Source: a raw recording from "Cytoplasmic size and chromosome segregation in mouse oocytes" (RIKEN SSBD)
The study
The authors make the cytoplasm of mouse oocytes smaller (halved) or larger (doubled), film controls alongside, and examine the spindle and chromosomes in meiosis I.

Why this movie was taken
It is one recording of a collection made to compare oocytes of different cytoplasmic size; nobody chose it for what it shows. Whether this oocyte is halved, doubled or control was not recorded. Left panel: confocal fluorescence, a maximum projection of 11 planes 4 µm apart, so depth is lost. No markers are named: green (EGFP channel) is probably spindle microtubules and magenta (mCherry channel) probably chromosomes, both inferred. Right panel: transmitted light, middle plane only. The field is 53 µm, 0.119 µm per pixel, so the whole cell may not fit. There are 162 frames about 5.17 min apart, 0 to 832 min; 38 are missing and black. The stage at the first frame is not recorded. Jumps of the whole field are probably re-centring. Images are smoothed, gamma 0.8, with fixed contrast per channel; bleaching is uncorrected.

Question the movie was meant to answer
How do the spindle and chromosomes behave over time in meiosis I, and does this depend on cytoplasmic size?

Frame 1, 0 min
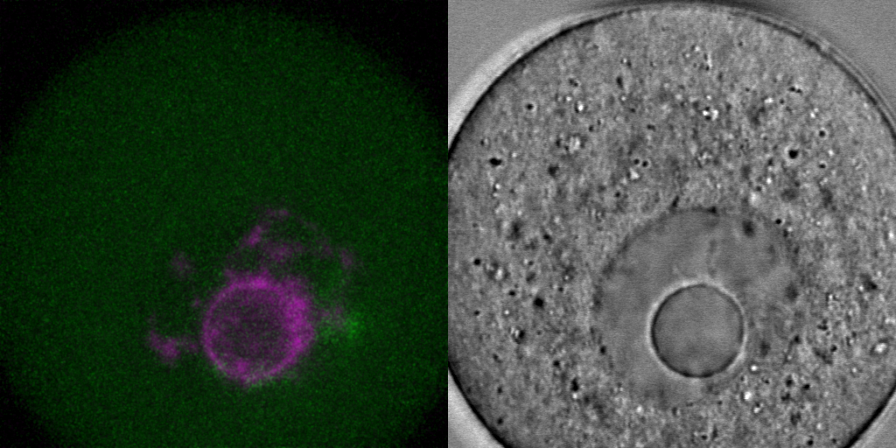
This is a fully grown mouse oocyte still in prophase I arrest, its nucleus (the germinal vesicle) intact. Transmitted light shows a smooth nucleus, about 24 µm across, holding one large nucleolus within granular cytoplasm. The probable chromosome signal wraps the nucleolus in a nearly complete ring, with strands and clumps reaching into the nucleoplasm. This resembles the surrounded-nucleolus configuration, which in other work marks oocytes competent to resume meiosis.

The probable microtubule reporter is diffuse through the cytoplasm, so no spindle exists yet. One brighter patch beside the nucleolus, near the nuclear edge in projection, is probably a microtubule-organizing centre.

In mouse oocytes generally, Cdk1 activation breaks down the nuclear envelope, and many acentriolar organizing centres, without centrosomes, build a spindle that slowly becomes bipolar. Paired homologues align, the spindle moves to the cortex, and anaphase sends one set into a small polar body. Cytoplasmic volume could matter by supplying spindle material and by diluting nuclear factors and checkpoint signals from kinetochores.

The visible outline suggests a diameter near 60 µm, smaller than a typical full-size oocyte and compatible with halving, but the treatment was not recorded, so that remains a guess.

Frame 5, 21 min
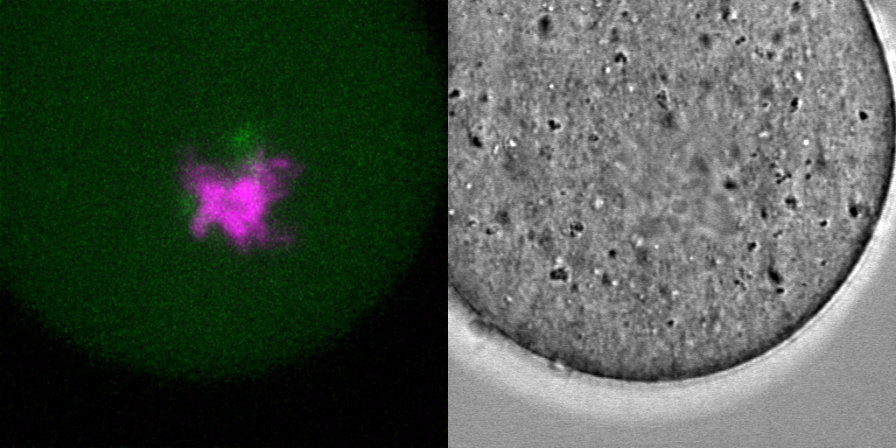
The oocyte has resumed meiosis. Its nuclear envelope broke down within the first recorded interval: by 5 min transmitted light shows neither nuclear outline nor nucleolus, only a smoother, granule-poor patch where nucleoplasm is mixing with cytoplasm. This is a large change for 5 min and coincides with a field shift, so an unrecorded pause is possible.

The chromosomes then gather and condense more gradually. At 5 min they still form a small hollow ring, about 8 µm across instead of 13 µm, as the nucleolus at its centre disassembles. The hollow fills by 16–21 min, leaving a compact, brighter cluster with short arms that are probably condensing bivalents. The scattered strands have drawn in, so the chromatin now spans about 13 µm instead of 24 µm. In human and pig oocytes actin cables and microtubules pull chromosomes into a cluster at this stage, but mouse oocytes are reported not to form one (PMC10014578), so the gathering here may owe more to the loss of the nucleolus it was wrapped around.

From 10 min, probable microtubule signal appears at one side of the cluster, and is more compact by 21 min. It is probably an organizing centre starting nucleation; no bipolar spindle exists yet.

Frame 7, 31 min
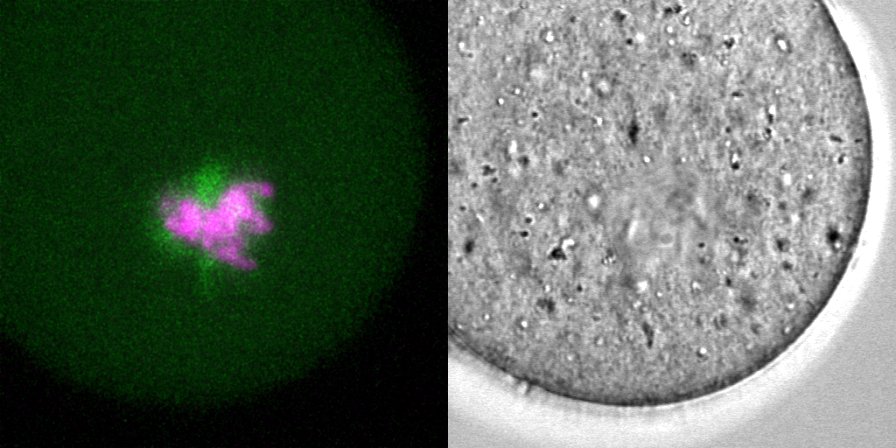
The oocyte is now nucleating microtubules from more than one side of its chromosomes, an early step of acentriolar spindle assembly. The probable organizing centre seen at 21 min brightens and broadens, and by 31 min its signal reaches into a notch between two chromosome lobes. From 26 min weaker signal appears on the far side and flank of the cluster, and a faint strand extends about 5 µm outward. These are probably additional organizing centres, or microtubules nucleated near chromatin. Ran-GTP can promote the latter in oocytes, but its gradient is dispensable for building the first meiotic spindle (PMC2556383), so organizing centres are the likelier main source. The signal remains patchy and unequal, so facing patches do not yet make two poles.

The chromosomes stay within about the same 13–14 µm, but their mass loosens into lobes with blunter, better-defined arms. Continued condensation of bivalents and early microtubule pushing could both contribute; rotation of the cluster in projection could also change its outline. Their distance from the visible cortex is essentially unchanged, so the field shift is not migration.

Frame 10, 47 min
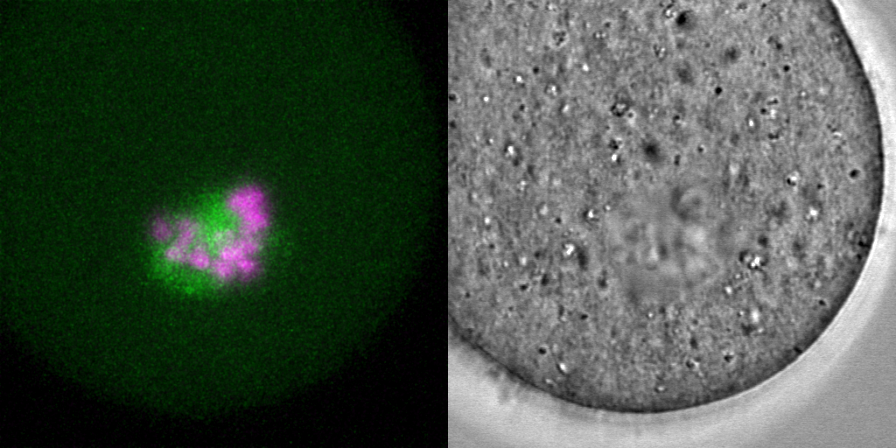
The oocyte's probable microtubules are merging into a ball-like mass, and the chromosomes are being displaced toward its surface. By 41 min the compact cluster has opened: microtubule signal fills the former notch, a second patch strengthens on the far side, and one chromosome body lies apart from the rest. By 47 min the signal is broader and more continuous, roughly 12 µm across, with the chromosomes curving around its centre as separate rounded bodies, probably single or touching bivalents.

The chromosomes' overall span hardly grows, about 14–15 µm, so this is mainly rearrangement. In other mouse oocytes, growing microtubules and chromosome-arm motors push bivalents outward before they form a belt around the young spindle. That probably applies here, although projection could make a partial shell look like an arc.

The granule-poor zone around the spindle also becomes clearer, consistent with microtubules excluding organelles, though focus may contribute. There are still no two opposed poles, and no clear migration toward the cortex.

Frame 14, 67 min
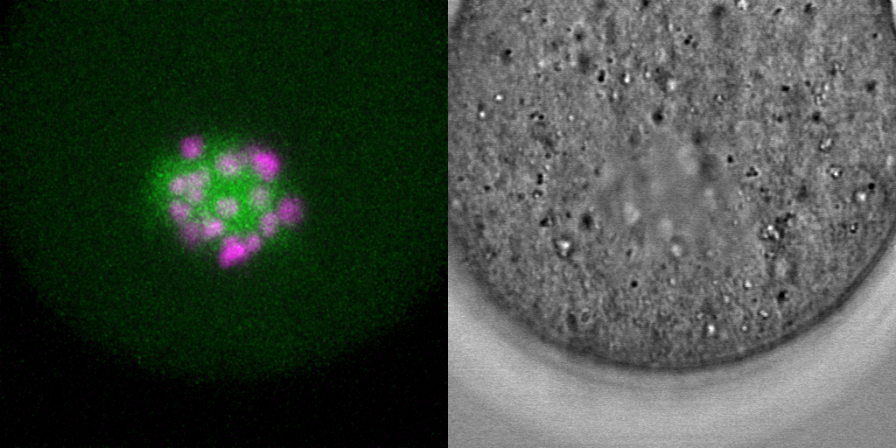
The oocyte's chromosomes have now spread over the surface of a growing microtubule ball, and most have come apart from their neighbours. By 57 min the curved mass seen at 47 min has split into clusters surrounding the probable microtubule signal. By 67 min about 13–15 rounded bodies, each 2–3 µm wide, can be distinguished. Most are probably single bivalents, with overlap hiding some of the 20 expected in mouse.

Their span grows modestly, from about 14–15 to 16 µm in the longer direction and more in the shorter. The bodies that appear central from 57 min probably lie above or below the ball, which favours a shell over a flat ring, though projection cannot prove it. This supports outward displacement, probably by growing microtubules and chromosome-arm motors.

Microtubule signal now fills the spaces between bivalents and extends beyond them on one flank, but it does not taper into two poles. With no axis there is no equator to align on, so this is not yet a prometaphase belt. The chromosome-to-cortex distance stays near 20 µm, so migration has not visibly begun.

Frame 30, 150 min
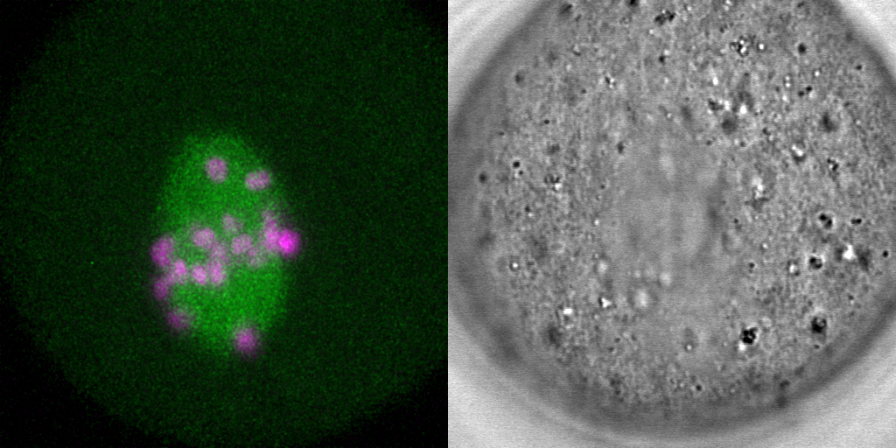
The oocyte has turned its microtubule ball into a bipolar spindle, and most bivalents now gather into a belt around its middle. Elongation comes first: by 83 min the mass is oval, about 20 µm long, with bivalents along its flanks, and by 124 min it is a barrel about 28 µm long. Width stays near 14–16 µm, so this is growth along one axis. In mouse oocytes generally, kinesin-5 slides antiparallel microtubules and turns a spherical spindle into a bipolar one (PMC12457643); that probably applies here.

Congression follows. At 124 min bivalents still lie near both ends, but by 150 min most form a slightly oblique band, leaving two toward one pole and one near the other. These are probably unaligned bivalents rather than separated homologues, so this is prometaphase, not anaphase. The small shortening to about 26 µm could be tilt.

The spindle also becomes more central while it elongates: its midpoint moves from about 21 to 24 µm from the nearest visible cortex by about 98 min and then stays there. Its nearer end still comes to about 10 µm from the cortex, but through lengthening, not migration.

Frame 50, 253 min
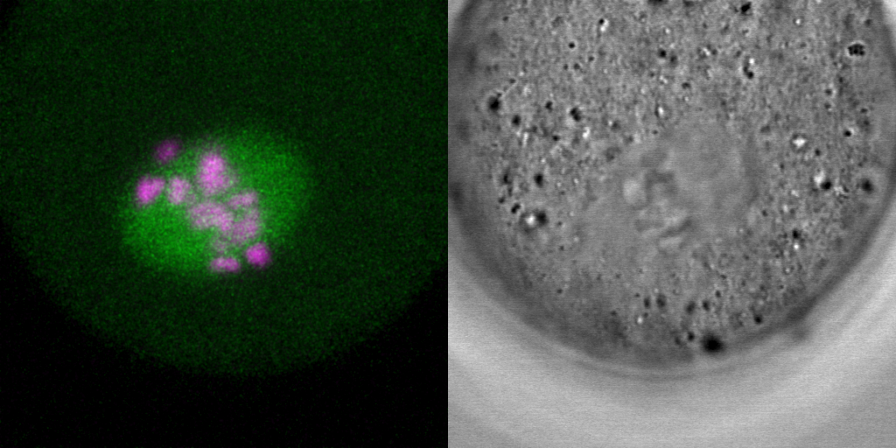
The oocyte is still in prometaphase, moving its stray bivalents onto the spindle belt while the spindle swings round and starts to leave the cell centre. At 165 min one bivalent still sits near each pole; by 186 min both pole regions are clear. The belt then looks loose, and at 202–217 min resembles an open ring with bivalents in two arcs. This is probably an equatorial ring seen obliquely rather than separating homologues, because the arcs merge again by 238 min. At 253 min most bivalents cross the spindle middle, but two or three lag toward one pole, so alignment remains incomplete.

The spindle keeps its barrel shape, about 15–16 µm wide, but shortens in projection from about 26 to 23 µm while its axis turns roughly 60°, mostly after 217 min. Tilt or true shortening could explain the lost length. Cytoplasmic forces could turn it, but rolling of the whole oocyte is not excluded. Its centre stays about 24 µm from the nearest visible cortex until 186 min, then comes to about 19–20 µm by 253 min while the oocyte's outline keeps its size. This is probably early off-centre migration, though rolling of an oocyte with an off-centre spindle could mimic it.

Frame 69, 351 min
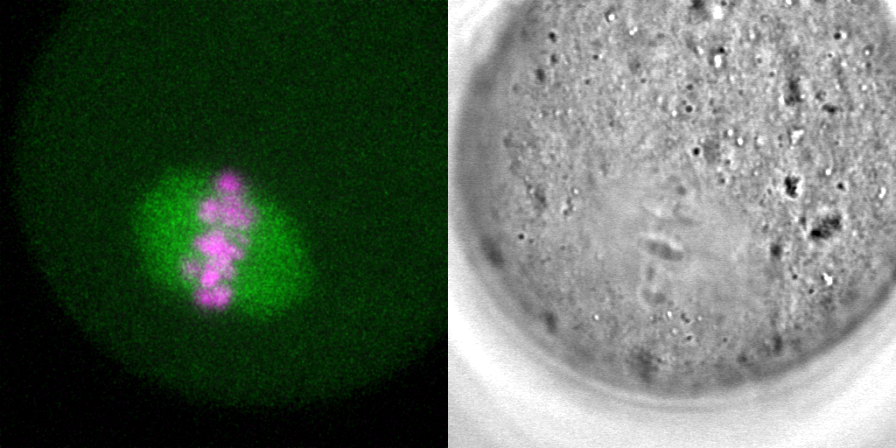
The oocyte has brought its bivalents into a much tighter equatorial plate, reaching late prometaphase or a metaphase I-like state. At 269 min the belt is still loose. By 284 min many bivalents are drawn out parallel to the spindle axis, while one lags near the spindle edge. By 295–300 min that straggler is no longer distinct and the narrow band lies almost square to the axis. The plate then loosens somewhat, and at 326–336 min one body sits beyond its end, at the spindle's margin; at 351 min the band is about 6–7 µm wide and 16 µm long, with both pole regions clear.

The lengthwise stretching suggests that homologues are increasingly pulled toward opposite poles while cohesin still joins them. That the edge bivalent lags fits other mouse oocytes, where bivalents in the inner part of the equator stretch before those at its rim (PMC12457643). Kinetochores and their attachments are not visible, so biorientation is inferred.

The spindle is now about 22 by 15 µm and turns another 50° or so in projection. The plate ends about 15° from perpendicular to the axis, so alignment may still be imperfect. The spindle's centre is about 18 µm from the nearest visible cortex, slightly closer than before, and anaphase has not begun.

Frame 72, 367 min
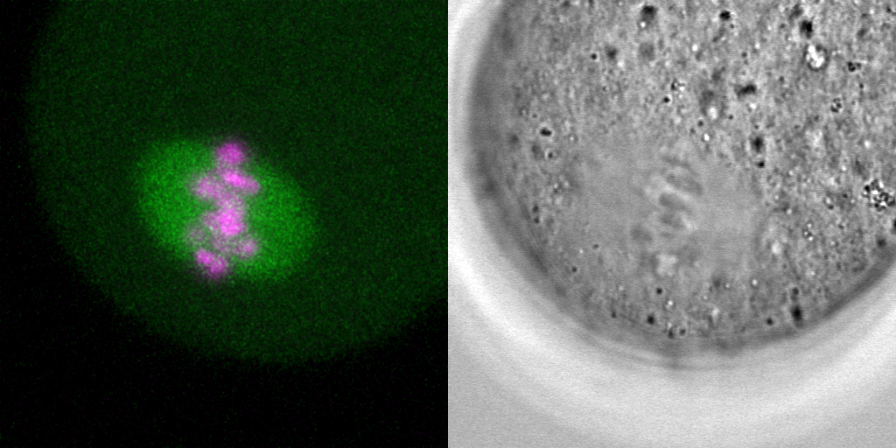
The oocyte holds its metaphase I-like state while its bivalents keep shifting within the plate. The chromosome band still spans about 16–17 µm across the spindle and keeps both pole regions clear. At 357 min bivalents near one end of the plate loosen into an open loop, which is no longer distinct by 362 min; by 367 min the band has a staggered outline. These are probably small movements of attached bivalents, with some rotation in projection, rather than separating homologues.

Transmitted light at 367 min shows several neighbouring bodies stretched roughly parallel to the spindle axis, strengthening the idea that opposing microtubule pulls keep the bivalents under tension. In other work, cohesin holds homologues together until APC/C activation lets separase cut it; nothing here reports that activity.

The spindle remains about 22 by 15 µm, and its earlier large turning has nearly stopped. The plate stays about 20° off perpendicular to its axis. The spindle's centre now lies about 16 µm from the nearest visible cortex, against about 18 µm at 351 min and 24 µm before it first left the centre. Each step is small, but together they amount to a slow approach to the surface, unless rolling of the oocyte brings an already off-centre spindle into profile.

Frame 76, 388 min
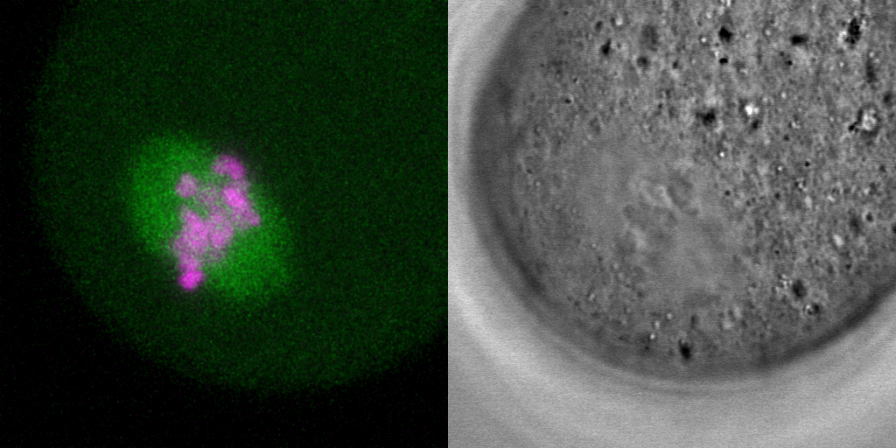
The oocyte briefly shows its tightest metaphase I-like plate so far, then its bivalents spread out again, without anaphase. At 372 min the staggered chromosome band straightens and turns more nearly perpendicular to the spindle axis. By 377 min it is at its thinnest, within about 10° of perpendicular and still about 16 µm across. This shows that much of the earlier obliqueness was reversible and supports an equatorial arrangement of the bivalents.

At 388 min the band is again about 9–10 µm deep, as a loose ring with one body displaced toward a pole. There are no two separating sets, and the spindle remains about 22–23 by 15 µm. Because the spindle also turned roughly 15°, a tilt of about 20° could open a ring-shaped plate this much while hardly shortening the projected spindle. True loosening, from microtubules still exchanging pulls on bivalents, is the alternative; the displaced body favours some of it.

The spindle's centre pauses at about 16–17 µm from the nearest cortex, clearly off-centre, and its axis lies almost parallel to that stretch of surface rather than pointing at it.

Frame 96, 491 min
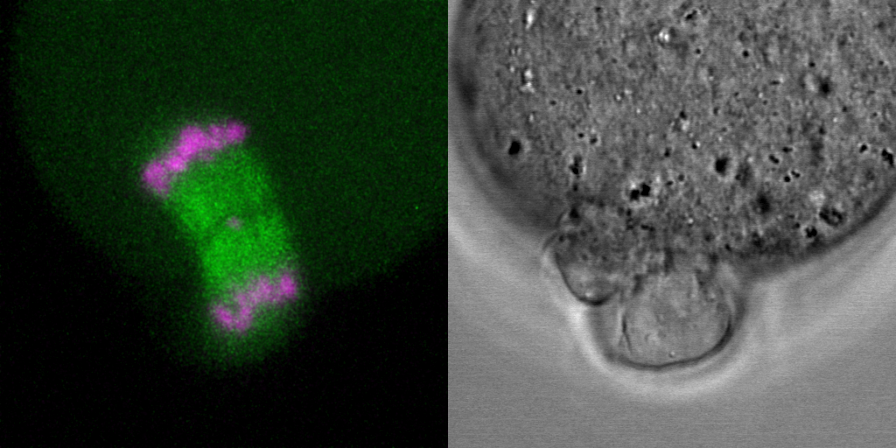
The oocyte has entered anaphase I and is pushing out its first polar body. At 475 min the bivalents still form one loose belt; by 486 min they have parted into two sets about 11 µm apart, both still under the cortex, and by 491 min the sets are about 19 µm apart, one inside a bulge about 13 µm wide. This implies APC/C activation and separase cleavage of arm cohesin, neither shown directly.

Migration came first: from 388 to 475 min the spindle's centre continued its approach to the nearest cortex, from about 17 to 12 µm, with little change in spindle length. In mouse oocytes generally, actin drives this movement. Yet at 475 min the spindle still lay nearly parallel to the surface. It swings upright only as the sets part, its axis tilting from roughly 75° to 35° off the surface normal, so that one set reaches the cortex, and the bulge rises there. In other mouse oocytes, actin assembled at anaphase onset pushes the spindle into the cortex and makes it protrude (PMC6168559); that probably applies here.

At 491 min microtubules bridge the sets as a narrower midzone, crossed by a faint dim line, probably at microtubule overlaps. A smaller granular bleb bulges alongside; cleavage is not complete. A chromatin body under 2 µm wide lies between the sets at 486 min and midway between them at 491 min, probably a lagging chromosome or chromatid.

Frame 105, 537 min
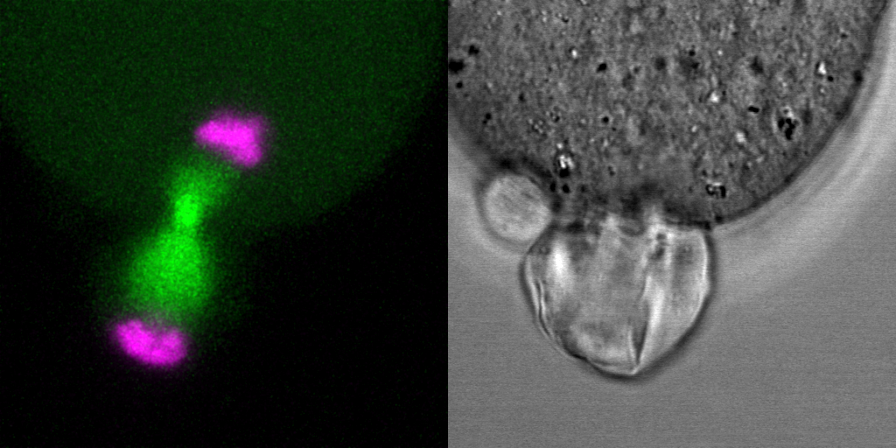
The oocyte completes most of anaphase I and constricts its spindle as the polar body forms. The chromosome sets separate quickly, from about 19 µm at 491 min to 26 µm at 506 min, then stay near 26–27 µm, each packing into a denser mass. Midzone microtubules probably slide apart meanwhile, and the spindle finishes turning until it stands nearly upright at the surface by 517 min. Its bundle narrows from about 9 to 4 µm by 506 min, then to roughly 3 µm at the oocyte–polar body boundary. A contractile ring is probably squeezing it toward a midbody, marked by a thin dim line across the waist. The bridge persists, so abscission is not shown.

The lagging body moves to the polar-body side. It is midway at 491 min, about 6 µm from the outer set and fainter at 496 min, then 4–5 µm from it at 501–517 min, and it merges with that set by 537 min. A second, brighter body trailing the outer set at 496 min is caught up sooner. The laggard was therefore probably delivered late rather than lost, though whether it belonged there cannot be told.

The bulge expands to about 22 µm, clear and folded by 506 min, and its diffuse reporter thins. Membrane damage is possible, but surface remodelling could also explain the folds. The bleb rounds into a separate-looking body about 8 µm wide.

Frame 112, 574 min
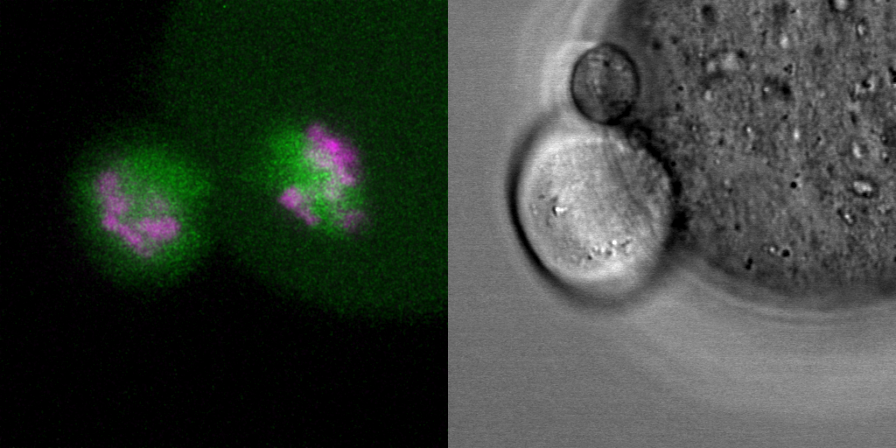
The oocyte dismantles its anaphase spindle and begins assembling microtubules for meiosis II. The midzone pinches from about 3 µm to a neck under 2 µm at the polar-body boundary by 558 min, probably the midbody. No bridge is visible at 574 min, so its microtubules have largely disassembled or been severed; abscission is likely but unproven.

The oocyte's chromosomes open from a dense mass into a ring by 558 min, then spread over about 12 µm by 574 min, with new microtubule signal among them. No nucleus reforms, consistent with the meiosis I–II transition in other mouse oocytes, where Cdk1 activity rises again without an S phase. No clear bipolar spindle is visible yet.

The polar body's chromosomes also loosen, while its microtubules lose their fan shape and become a diffuse cloud. It rounds to about 18 µm, its folds smooth, and it retains reporter, so surface remodelling now seems likelier than lasting membrane damage.

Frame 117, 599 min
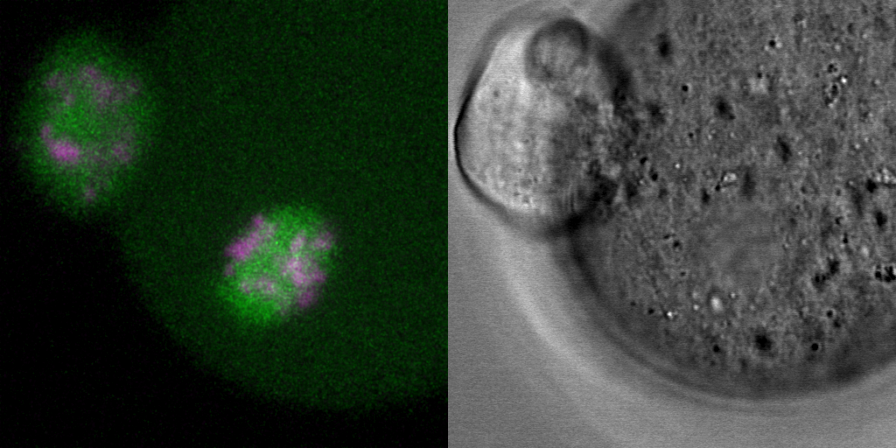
The oocyte is assembling its meiosis II spindle as a compact microtubule mass with chromosomes spread around its flanks, an early prometaphase II-like state. Probable microtubule signal strengthens and fills in by 579 min. The mass looks about 17 by 12 µm at 589 min and roughly 15 by 12 µm at 599 min, so elongation is not sustained in projection and two stable poles are not yet clear. Separate chromosome bodies resemble the 67-min arrangement, but are probably homologues' sister pairs rather than bivalents. Organizing centres and tubulin left from anaphase probably let assembly start quickly. Transmitted light shows a granule-poor zone there, consistent with organelle exclusion.

The spindle's distance from the polar-body chromosomes first dips from about 23 to 20 µm and then, after 589 min, grows to 28 µm, while the spindle stays roughly 11–14 µm from the nearest cortex. It may be moving beneath the surface, but rolling also contributes: the small body swings over the polar body.

The polar body's chromosomes scatter and mostly dim, perhaps through dispersal or decondensation, though depth could contribute. It builds no clear spindle.

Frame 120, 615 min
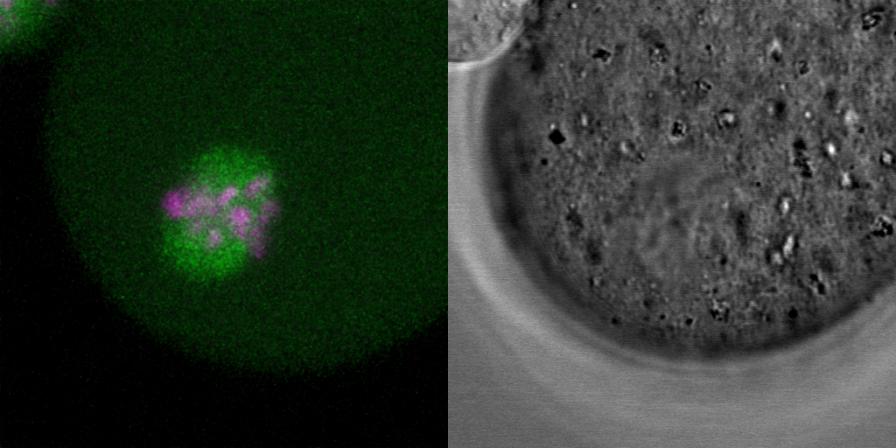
The oocyte has given its meiosis II spindle two recognisable ends, and its chromosomes are collecting into a loose belt between them, a prometaphase II-like state. By 605 min probable microtubule signal caps both ends, and by 610 min the caps are clear, with most chromosomes in a band across the middle. The spindle is now about 17–18 by 11–12 µm. At 615 min the belt remains uneven and oblique, with one chromosome body jutting from its edge, so alignment is unfinished.

Meiosis I took about 140 min from first microtubule signal to belt; here it takes some 35–50 min, the start being blurred by missing frames. Tubulin and organizing centres inherited from anaphase probably help, and in other mouse oocytes the cytoplasm at meiosis II is richer in spindle factors such as TPX2 and Prc1 (PMC2556383, PMC7253481). Rolling could also have turned an existing belt edge-on.

The spindle lies about 30–35 µm from the polar-body chromosomes, up from 28 µm (the last value is limited by the field edge), yet still about 15 µm from the nearest cortex. Rolling or movement beneath the surface remains possible.

